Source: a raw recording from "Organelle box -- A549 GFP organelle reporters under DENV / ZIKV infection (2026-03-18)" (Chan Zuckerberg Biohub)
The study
Live A549 human lung adenocarcinoma cells, each well carrying one GFP-tagged organelle marker, are imaged in 3D every 6 h on a spinning-disk confocal, in Dengue-infected, Zika-infected and uninfected wells.

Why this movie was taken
It is one of 9 fields of Dengue well C4 with the ATG101 marker, part of a systematic collection and not chosen for what it shows; Zika (D4) and uninfected (A4, B4) fields allow comparison. Left panel: GFP-ATG101, a marker for autophagosome formation sites, as a maximum projection that may not span the whole cell depth (gamma 0.7, fixed contrast; brightest parts can saturate). Right panel: label-free phase of the same field, one plane, reconstructed from brightfield. 0.353 µm per pixel. Only 4 frames, at 0, 6, 12 and 18 h after the first; filming began a few hours after virus was added, exact delay and dose not given. No channel shows which cells are infected. Cells can move, divide or detach unseen between frames. No correction for bleaching, drift or focus. Fields of one well may overlap and are not independent replicates.

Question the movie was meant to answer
Do the distribution and brightness of GFP-ATG101, and the cells' number and shape, change over 18 h in a Dengue-exposed well, and if so how?

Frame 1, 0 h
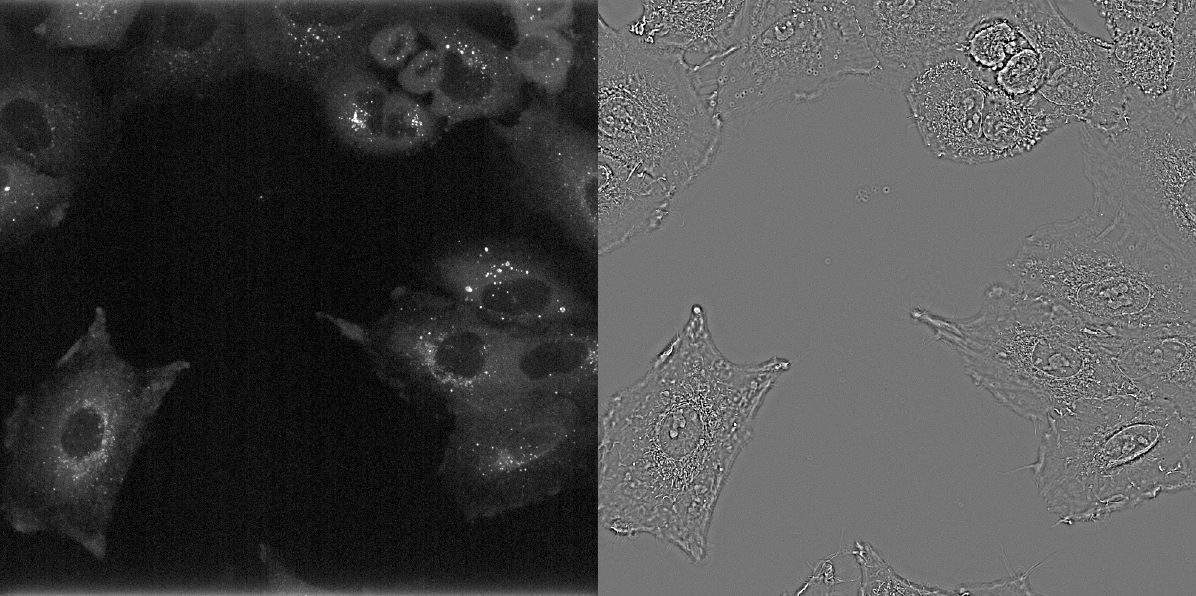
These A549 lung epithelial cells carry GFP-tagged ATG101, a subunit of the ULK1 complex with ATG13, FIP200 and ULK1. In other work, active mTORC1 restrains this complex in fed cells; starvation or organelle damage lets it gather on ER-associated membrane, where it recruits the lipid kinase and ATG9 vesicles that start an autophagosome. Dengue builds its replication sites on ER membranes and is reported both to exploit and to disrupt autophagy, so the experiment asks whether ATG101 redistributes as exposure lengthens.

Now most ATG101 is dispersed through the cytoplasm and largely excluded from the nuclei, which appear as dark ovals, while a minority sits in puncta, mostly perinuclear. Cells differ: some hold many fine dots, one at the right has fewer, larger spots, and a compact pair of nuclei at the top is flanked by two dense clusters, either a binucleate cell or two recent daughters. The larger spots could be merged assembly sites, protein aggregates or tag retained in lysosomes. Beside that pair, two small rounded cells with diffuse signal could be post-mitotic or dying. Most others are spread around open substrate, some with tapered protrusions. Filming began after virus addition, so this is no uninfected baseline, and puncta alone do not measure autophagic flux.

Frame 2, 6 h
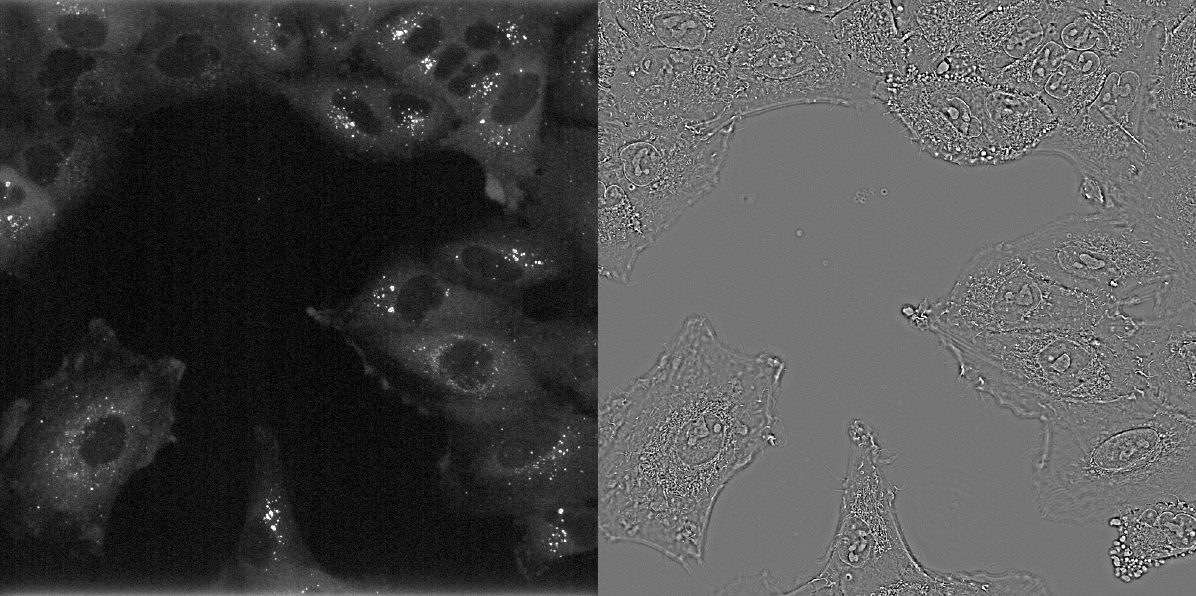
The population is still growing and moving, while ATG101 gathers into coarser puncta in several cells. The average punctum is about a third brighter than at 0 h, yet puncta per cell-covered area have not risen, and part of the change comes from coarse-spotted cells arriving. The cell at the right with a few large spots has probably divided: two smaller neighbours now occupy its place, each with similar spots beside its nucleus. The two small rounded cells at the top are gone as such, and spread cells with small, closely packed nuclei lie there, favouring post-mitotic daughters over dying cells. The adjacent nuclear pair still shares one outline, but its nuclear centres have moved from about 12 to 20 µm apart, each with an ATG101 cluster, so two daughters not yet parted now look likelier than a binucleate cell.

In other cells, initiation sites usually last only minutes, so large spots at both times suggest repeated assembly or longer-lived aggregates or lysosomal tag. The lower-left cell instead keeps fine dots, with a weaker perinuclear concentration. Two cells with coarse puncta are now visible at the lower edge, one tapering into open substrate, the other blebbing, perhaps from stress or respreading. This uneven response could reflect infection, nutrient state or reporter level; nothing here separates them.

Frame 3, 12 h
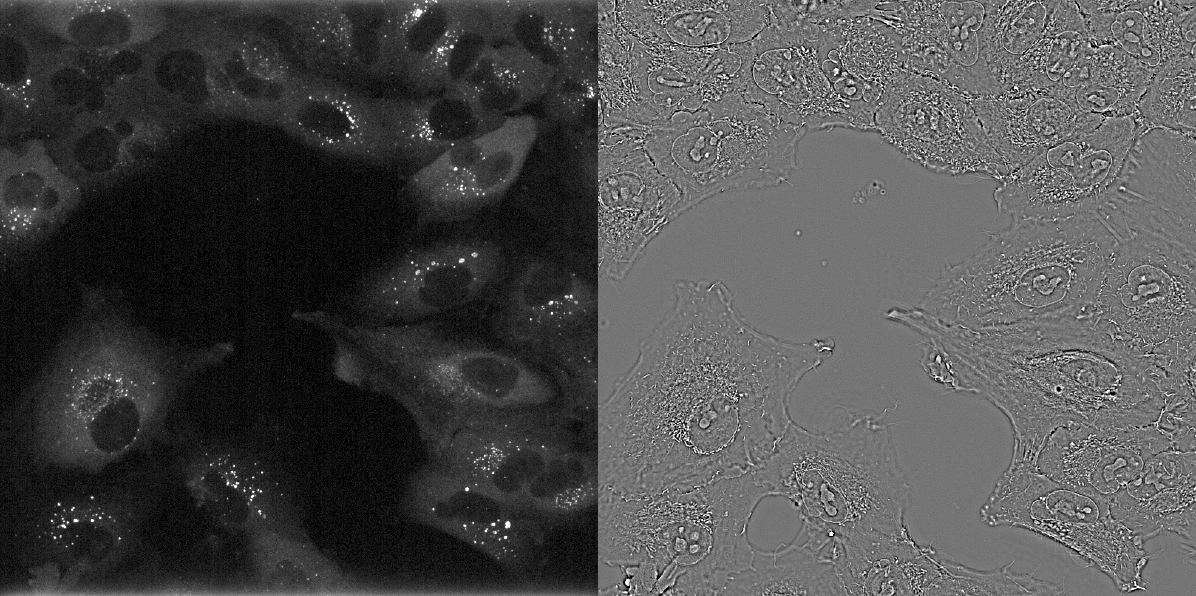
The cells keep spreading into open substrate and meet new neighbours: the lower-left cell, isolated until now, touches the coarse-spotted cells below it, with a round hole left beside their contact. The adjacent nuclear pair is now about 44 µm apart, with one ATG101 cluster beside each nucleus, so these are probably daughters that had stayed closely joined. The likely sister cells at the right also separate, both keeping large spots. Such inheritance fits slowly cleared aggregates or lysosomal tag better than fresh assembly alone, although 6 h gaps could hide turnover.

At the lower right, two closely apposed nuclei with ATG101 clusters on their outer sides replace the flat cell with one elongated nucleus, probably another division, though a neighbour could have moved in. Beside them the blebbing cell has probably respread.

In the lower-left cell the fine dots become one-sided, but so do the granular and filamentous organelles seen in phase, probably mitochondria, while the nucleus lies to the other side. The whole cell has therefore repolarised, perhaps around its microtubule-organising centre, rather than ATG101 alone being transported. The fine-dotted cell at the right also gathers its dots to one side.

One compact, angular cell with a lobed nucleus near the separated pair stands out in diffuse ATG101. It is probably the spread lobed-nucleus cell seen at 6 h, only slightly dimmer then, so a steady, higher reporter level explains it better than a new rise. No widespread death or uniform ATG101 response is evident, and infection remains unresolved.

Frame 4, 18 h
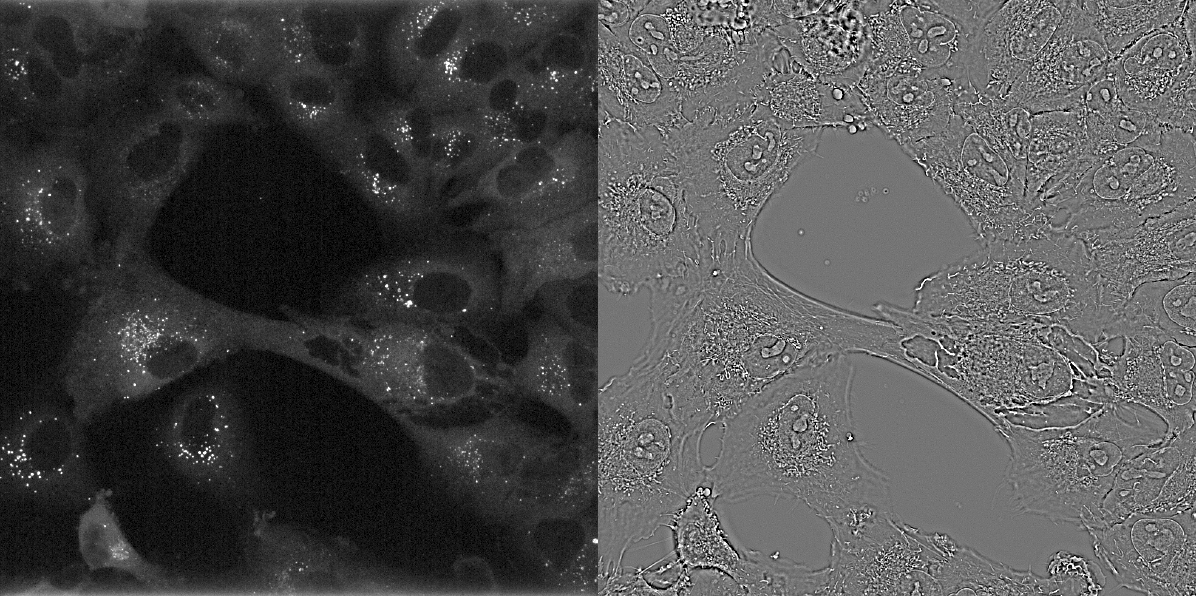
The cells are closing the open substrate, now about 14% of the field against 20% at 12 h. The lower-left cell and its fine-dotted neighbour across the gap had pointed protrusions toward each other at 12 h, and a continuous band of cytoplasm now joins them, splitting the gap in two; the lower-left cell has also joined the cell above it, so the upper opening is fully enclosed. The band's smooth, inward-curved edges, with fine lines running along it, suggest actomyosin tension between anchored ends. Overlap or adhesion is likelier than fusion, though I cannot resolve a boundary. Behind the right-hand cell, openings crossed by thin strands lie where cytoplasm was continuous at 12 h, so that cell is probably pulling away from its neighbours there; the opening at its front is more likely incomplete contact.

The lower-left cell keeps its one-sided cluster of fine ATG101 dots, and their summed signal has almost doubled since 12 h, by more assembly, slower loss or piling-up in a thicker region. The coarse-spotted cells below it and one of the likely sisters at the right keep large spots, so these patterns outlast migration and new contact. The compact, lobed-nucleus cell has apparently flattened and dimmed by only about 15%, so thickness explains little of its brightness.

A compact, diffusely bright cell at lower left, and rough-textured or rounded cells at the upper and lower edges, could be dividing, detaching or dying. Most cells remain spread, with no uniform ATG101 shift by 18 h.

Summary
ATG101 helps hold together the ULK1 complex, which in other work gathers on ER-associated membrane to start autophagosomes. In these A549 cells, much of it stayed diffuse in the cytoplasm, with puncta mostly near nuclei. At 0 h, fine-dotted, coarse-spotted and nearly dot-free cells coexisted around open substrate. By 6 h several cells held coarser puncta, and two neighbours with similar large spots had replaced one coarse-spotted cell, probably after division. The adjacent nuclear pair moved from about 12 to 20 to 44 µm apart, each nucleus keeping a cluster, so these were probably daughters. By 12 h the lower-left cell's fine dots and its other organelles had shifted to one side of the nucleus, and at 18 h the dots there were almost twice as strong. Cells spread and entered from the edges, and by 18 h a cytoplasmic band divided the remaining gap while cytoplasm behind the right-hand cell tore open into gaps. Large spots seen at successive times could be repeated assembly sites, aggregates or lysosomally retained tag, so their number does not measure autophagic flux.

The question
Partly. Typical cytoplasmic brightness stayed steady. Puncta per cell-covered area barely changed, but puncta became about a third brighter by 6 h, and their share of the cells' light rose from about 4 to 6%. Countable nuclei rose from about 19 to 31, through probable division and entry, and open substrate fell from 44 to 14% of the field. Growth and closure cannot be credited to Dengue: four uninfected fields from two wells closed similarly (34-47% open falling to 6-25%), and also contain coarse spots, binucleate cells and rounded cells. The puncta share fell in three of those fields and held in the fourth, and rose only slightly in a second Dengue field (4.3 to 4.6%). A small Dengue-linked retention of puncta is therefore possible but not shown: all Dengue fields come from one well, infected cells are unmarked, and saturation and focus affect the measure. In other work, Dengue raised LC3 puncta in A549 cells by 36 h (PMC8540618), later than this movie may reach.

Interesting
1. Coarse ATG101 spots seem to persist through division and separation of probable sisters, still recognisable in one at 18 h. They could be slowly cleared aggregates or lysosomal tag. Confidence is moderate for persistence, low for identity. Minute-scale imaging, photobleaching recovery, and FIP200, p62 and LAMP1 co-labelling would separate these from active initiation sites.

2. In the lower-left cell, fine dots gather beside the nucleus at 12 h together with the phase-visible organelles, probably mitochondria, so the cell as a whole repolarises; the dots' signal rises only later, by 18 h. The shared shift is clear; its cause is a guess. Centrosome, Golgi and viral dsRNA or NS3 labelling, with dynein inhibition, would test it.

3. The cytoplasmic band across the gap at 18 h has smooth, inward-curved edges, while the cell at its right end parts from neighbours behind it, as if pulled. Confidence is moderate for tension, low for whether the cells adhere, overlap or fuse. Membrane, E-cadherin and actin labelling would show the boundary; myosin inhibition or laser cutting would test tension.

